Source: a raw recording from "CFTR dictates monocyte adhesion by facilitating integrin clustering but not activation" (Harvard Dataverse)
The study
The authors ask how CFTR, the channel mutated in cystic fibrosis, bears on monocyte adhesion and on integrins. Flow-chamber movies were made on three days, with or without the chemokine CCL2 and with 0, 10 or 50 µM CFTR inhibitor.

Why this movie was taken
It is one of many fields recorded to compare these conditions, not chosen for what it shows. Here there is no CCL2 (inferred from the folder label) and 50 µM inhibitor (compound and timing not recorded). The monocytes' source is not recorded for this assay. The paper describes a chamber coated with P-selectin and ICAM-1. Single panel, transmitted light with DIC-like relief; nothing is fluorescent, so integrins cannot be seen. Dark bands at top or bottom appear to be channel walls. Flow runs right to left (inferred from motion); shear stress and time since flow began are unknown. 30 raw frames, 0.1 s apart (rate inferred), 0 to 2.9 s; about 0.97 µm per pixel (inferred), field about 500 µm wide. No registration or shading correction. 'Adherence' names the assay, not each cell's behaviour.

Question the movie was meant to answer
How do monocytes behave on the coated surface under flow with the CFTR inhibitor and no CCL2?

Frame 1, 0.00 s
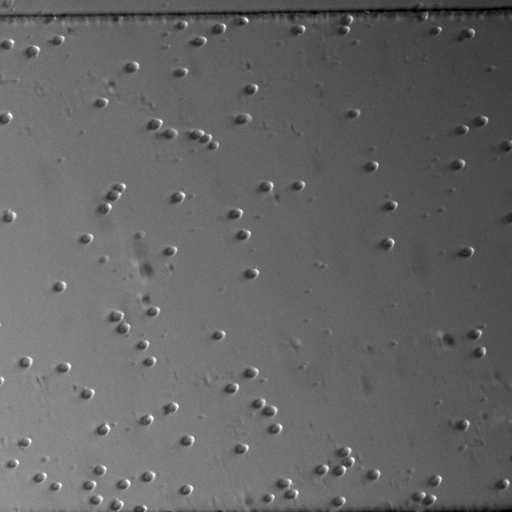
Monocytes leave the blood in steps, and this chamber rebuilds the first ones on a coated floor. PSGL-1 on the monocyte's microvilli binds P-selectin through bonds that form and break quickly, so flow can roll the cell along. The β2 integrins LFA-1 and Mac-1 can then hold ICAM-1. They bind it weakly when bent and firmly once signals inside the cell extend them through talin and kindlin. CCL2, acting through CCR2, normally supplies such a signal, but here it is absent. Any firm arrest would therefore have to come from selectin engagement, prior activation or some effect of the inhibitor. CFTR conducts chloride and bicarbonate, and the experiment asks whether blocking it changes this adhesive balance.

Roughly 90 monocytes lie at the surface, mostly single, with a few in pairs or short chains. Such groups could form when a held cell catches others passing by, or the cells may have arrived already clumped. Nearly all are compact and rounded, about 10–15 µm across, without broad lamellipodia, so they have not visibly spread or begun crawling. That shape fits rolling, tethered or recently arrested cells equally well. Only displacement in the coming frames can separate these states, and integrin conformation remains unseen throughout.

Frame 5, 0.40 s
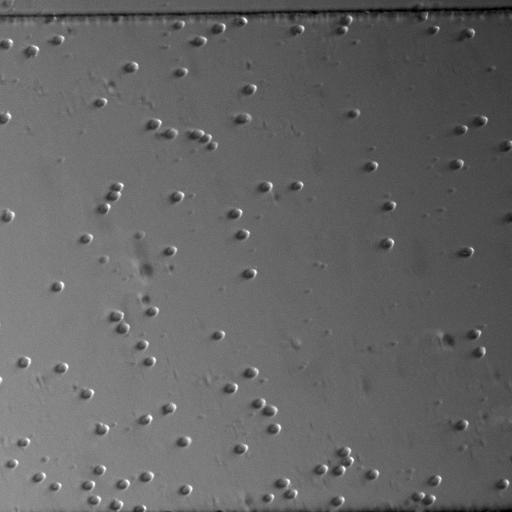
The monocytes now separate into slow rollers and cells that stay put. Most creep downstream by about 0.5–1.5 µm in 0.4 s, and the fastest, in the downstream half toward the lower wall, covers about 3 µm, more than half of it in the last 0.1 s, while fixed marks on the floor do not shift. In other work leukocytes carried freely through venules exceed 1000 µm/s and rollers can slow to as little as 2 µm/s (PMC8230032), so adhesive bonds are very likely braking these cells. The simplest account is PSGL-1–P-selectin rolling: bonds break at the trailing edge as new ones form in front. Surface relief changes on one moving cell, consistent with rotation, though rotation is not resolved for most.

Others, including several cells in the chains, show no clear displacement. They could be integrin-arrested or merely paused on long-lived selectin tethers; 0.4 s cannot decide. In one cluster, the upper cell advances about 2 µm past its stationary neighbour, so that contact is not a rigid clump. No capture or detachment is evident, and without an untreated field none of this can be credited to CFTR inhibition.

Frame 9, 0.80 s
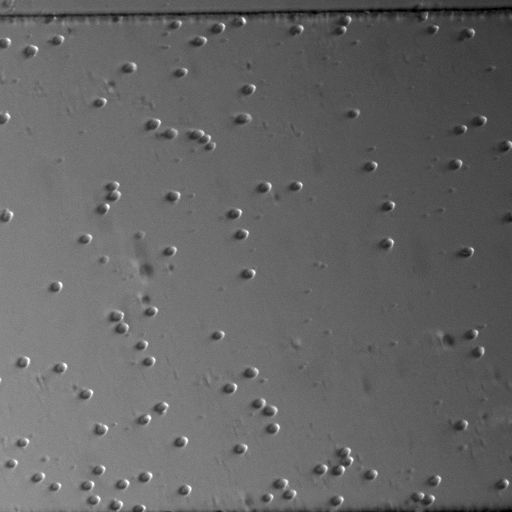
Rolling now shows a jerky side. One monocyte in the downstream half, toward the lower wall, moves only 1–2 µm in the first 0.2 s, then lurches about 4 µm in the next 0.1 s and about 2 µm more by 0.80 s. Its relief changes during the lurch, as it would if the cell turned. Probably the last load-bearing tether or tethers broke before replacements formed upstream; in neutrophils rolling on P-selectin, the break of a single tether makes the cell jump forward (PMC4928115), by about 2 µm (PMC8230032), so this lurch may have needed more than one failure. It slows without stopping, so partial re-tethering is plausible but not yet shown.

Most other cells roll more evenly, covering about 0.5–1 µm over the interval and rarely more than 3 µm. The upper cell of the three-cell cluster moves about 4 µm past a neighbour that stays put, so shared flow does not impose a shared speed: each cell's own bonds do much of the braking. Several monocytes still show no measurable displacement after 0.8 s, which strengthens the case for arrest or long pauses without identifying integrin as the cause.

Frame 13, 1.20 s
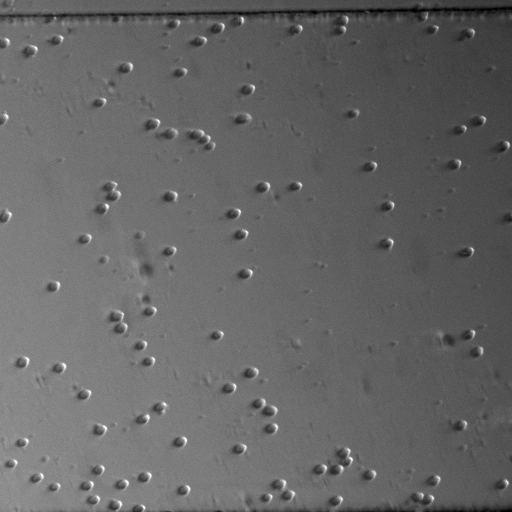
The lurching monocyte has been braked: it now moves only 1–2 µm in 0.4 s, against the roughly 6 µm it covered in 0.2 s. That upgrades re-tethering from plausible to likely, probably through fresh PSGL-1–P-selectin bonds on the part of the cell newly turned toward the floor. It does not show integrin arrest, since the cell still creeps.

The upper cell of the three-cell cluster slows too, from about 4 to 2 µm, while its neighbour stays fixed. One cell's speed therefore fluctuates, so "roller" and "slow cell" are momentary states set by how many bonds bear load. The fastest cells advance about 3 µm, most in increments of 1 µm or less. In a touching pair near the upper wall, one member covers 2–3 µm while its partner makes only about 0.5 µm, although both had been rolling before; contact does not lock them together.

The same set of monocytes remains, with no capture, detachment or spreading. Several have held position for 1.2 s, which still fits either arrest or long pauses.

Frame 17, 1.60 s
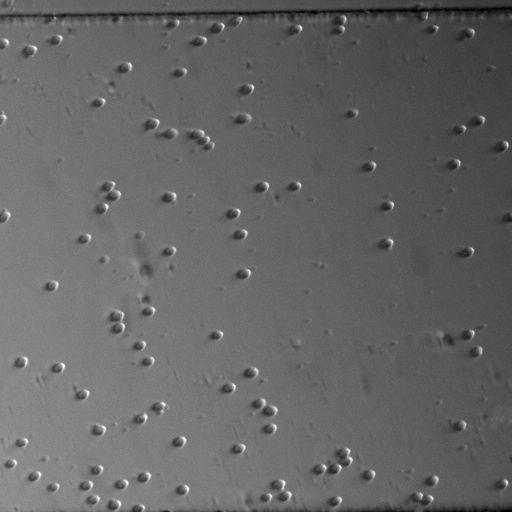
Rolling passes through an interval without large slips. Most mobile monocytes advance only about 0.5–1 µm in 0.4 s and the fastest about 3 µm, none by much more than 1 µm in any 0.1 s. Bond formation under these cells is probably keeping pace with bond breakage, so load passes between tethers in small steps. A spell without a slip is expected by chance in so short a window and need not mean the cells are becoming activated: the typical roller is no slower than before.

One touching pair in the downstream half separates the two behaviours clearly: the lower cell creeps about 2 µm past its partner, which does not move. Similar local flow and a shared surface therefore give different outcomes, pointing again to each cell's own adhesion.

Several monocytes have now held position for 1.6 s. In other work neutrophil tethers on P-selectin lasted from about 0.1 s to a few seconds, and the longer ones came with local integrin activation even without chemokine (PMC9692129). These cells could therefore rest on long-lived tethers, on several bonds at once, on integrin, or on a mix. They remain rounded, and no cell visibly detaches or spreads.

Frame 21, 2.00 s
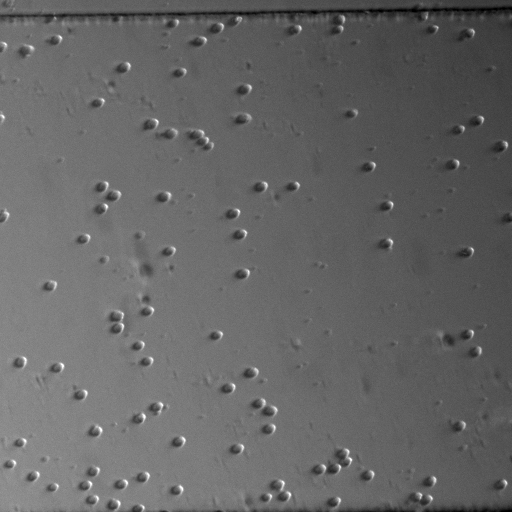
Rolling turns jerky again, so the preceding interval was probably a chance lull. The upper monocyte of the three-cell cluster creeps for 0.2 s, steps about 3–4 µm in the next 0.1 s, then slows, covering about 6 µm while its neighbour stays put. A single cell just upstream creeps about 1 µm until 1.8 s, then accelerates over the last two frames, taking its largest step, about 2.5 µm, in the final 0.1 s. Toward the lower wall, another roller that had barely been creeping jumps about 3 µm between 1.7 and 1.8 s.

Several slips thus fall within about 0.3 s of one another, and the cluster cell and its upstream neighbour begin almost together, so a brief local disturbance cannot be excluded. A pulse across the whole field is unlikely, because the typical roller keeps its speed, about 0.8 µm in 0.4 s. Each slipping cell more likely lost its own rear PSGL-1–P-selectin tethers, with newly loaded bonds then braking it. Whether the upstream cell has been braked is not yet visible.

Several monocytes have now held position for 2 s, rounded and unspread. Longer pauses strengthen the case for multiple bonds, but still cannot separate selectin from integrin.

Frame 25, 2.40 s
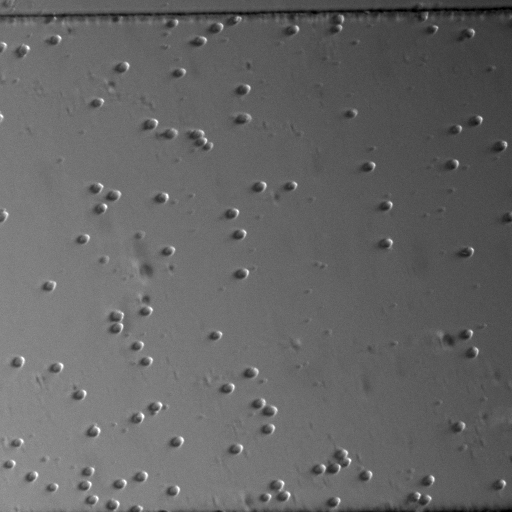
Rolling continues as brief slips followed by braking. The upper monocyte of the loose three-cell cluster hardly moves at first, then covers most of its roughly 6 µm between about 2.1 and 2.3 s before slowing again. Its outline smears at 2.20 s and sharpens by 2.30 s, so it probably moved during the exposure or briefly rose on stretched tethers. Loss and replacement of PSGL-1–P-selectin bonds would explain both the slip and the recovery.

The gap between this cell and its neighbour, which stays put, now widens. Any attachment between the two is therefore too weak to drag the neighbour along or hold the roller back.

The single cell just upstream has been braked: after its 2.5 µm step in 0.1 s it creeps only 2–3 µm in 0.4 s. Near the lower wall, another cell covers about 5 µm in smaller increments. Several monocytes have now held position for 2.4 s, and none visibly detaches or spreads.

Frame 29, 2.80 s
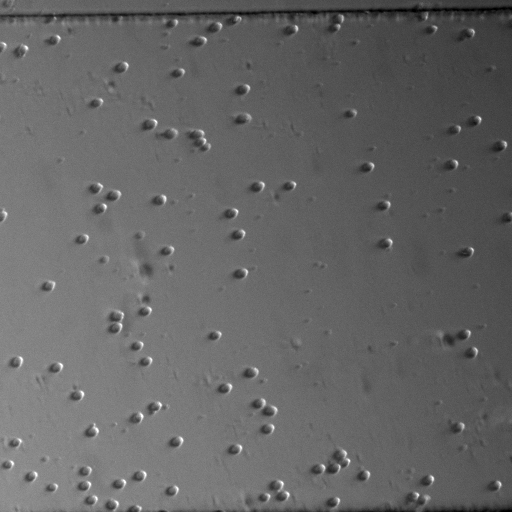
Rolling is mostly slow again, and the loose cluster completes a slip-and-brake cycle: its upper monocyte, which covered about 6 µm in the previous interval, now moves no more than about 1 µm. That sharp braking probably reflects several fresh PSGL-1–P-selectin bonds sharing the load. It could also be the start of integrin arrest, but 0.4 s is too short to tell.

The single cell just upstream still creeps about 2 µm and drifts about 2 µm across the flow, as it could if off-centre tethers steer it; rolling neutrophils pivot sideways when an off-centre tether takes the load (PMC4928115). The fastest, near the lower wall at the upstream end, covers 4–5 µm, about half of it in one 0.1 s slip. One downstream monocyte shows a small surface knob more clearly, either turned into view by rotation or newly protruded.

Several cells have held position for 2.8 s, still rounded, and no detachment is visible. With inhibitor and no CCL2, this field therefore supports both slow rolling and sustained holding, but without controls it cannot show what CFTR contributes.

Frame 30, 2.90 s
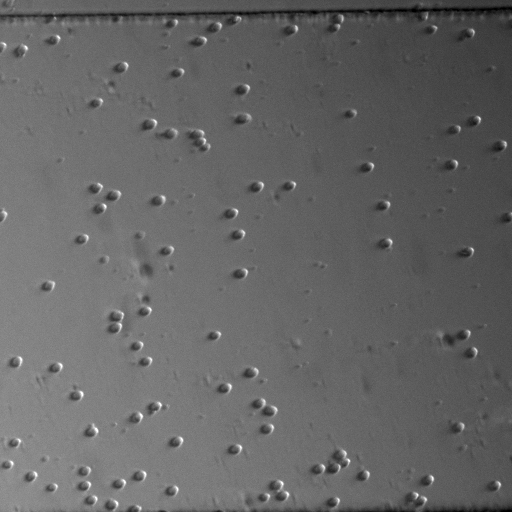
Most monocytes stay held or creep by no more than about 1 µm in this last 0.1 s, but one slips. The upstream member of the pair near the lower wall advances 1–2 µm, roughly 15 µm/s, while its partner moves about 1 µm or less. Its outline, smeared at 2.80 s, is sharper now, and it had already gained about 1 µm by then, so the slip was under way or the cell briefly lifted. Loss of its rear PSGL-1–P-selectin tethers would explain the step; whether new bonds catch it lies beyond the movie. The two were already touching, and the slip also shifts the cell slightly toward the wall, so it presses against or slides around its slower partner rather than making a new contact.

The single cell upstream of the loose cluster keeps creeping, by about 1 µm, without lurching.

Several cells have held throughout 2.9 s, rounded and unspread. Without CCL2, inhibitor-treated monocytes here can therefore roll jerkily or hold, but neither integrin's share nor CFTR's effect can be judged from this field alone.

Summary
PSGL-1 on monocytes can form short-lived bonds with P-selectin that let flow roll the cells, while activated β2 integrins can hold ICAM-1. Only motion is visible here; the bonds are inferred. From 0 s, roughly 90 rounded monocytes sit at the surface. Most mobile cells creep downstream by about 4–11 µm in 2.9 s, typically 2.5 µm/s, slowly enough to imply adhesive braking. About eleven do not measurably move.

Rolling is jerky in a minority of cells. One monocyte toward the lower wall advances about 10 µm by 0.80 s, some 6 µm of it in 0.2 s, then slows. The upper cell of the loose cluster moves about 12 µm between 1.60 and 2.40 s, then nearly stops by 2.90 s, leaving its neighbour behind. Slips cluster loosely around 1.7–2.3 s, but the typical roller keeps its speed, so each cell's own tethers probably fail and re-form, although flow was not measured and a local disturbance is possible. No capture from flow, detachment or clear spreading is visible; cells at the downstream edge simply roll out of the field.

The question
On this coating, without CCL2 and with inhibitor, most monocytes roll slowly and unevenly, and a minority hold position for 2.9 s. Comparing 0.00 with 2.90 s shows both behaviours; 0.80, 1.60 and 2.40 s show the slips and braking.

The movie answers the descriptive question partly. It shows that adhesion persists under these conditions, but not whether the held cells are integrin-arrested or on long selectin pauses, nor how cells are first captured. It cannot show what CFTR inhibition changes. Two untreated fields from the same day, also without CCL2, show the same mix, with typical rollers at about 3.3–3.5 µm/s. A second inhibitor field has rollers at about 2.8 µm/s and almost no held cells, so held fraction varies strongly between fields of one treatment, and the small speed difference needs many fields to test. The compound, exposure time and shear stress are also unrecorded.

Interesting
1. Held monocytes obstruct rollers. In the touching three-cell chain, the upstream two cells close up against a held cell by about 4 and 7 µm and shift 2–4 µm sideways by 2.90 s; a nearby pair slides past instead. Crowding could therefore slow rollers independently of their own bonds. The movement is clear, the cause uncertain. Test: compare rolling speeds at low and high cell density, and block L-selectin or PSGL-1 to probe cell–cell contacts.

2. Several held cells look slightly larger or longer than rollers from 0.00 s on, by roughly 10–15% in the five that stand alone. They could be a monocyte subset, or beginning to flatten. Confidence is low, since few cells are involved and orientation affects outlines. Test: measure outlines blind to motion, label CD14/CD16, and image contact area by interference reflection.

3. A knob appears on one downstream roller by 2.40–2.90 s. It might be a bleb, a tether root or a feature rotated into view. Confidence in its nature is low. Test: fast membrane-dye imaging, with P-selectin blockade.

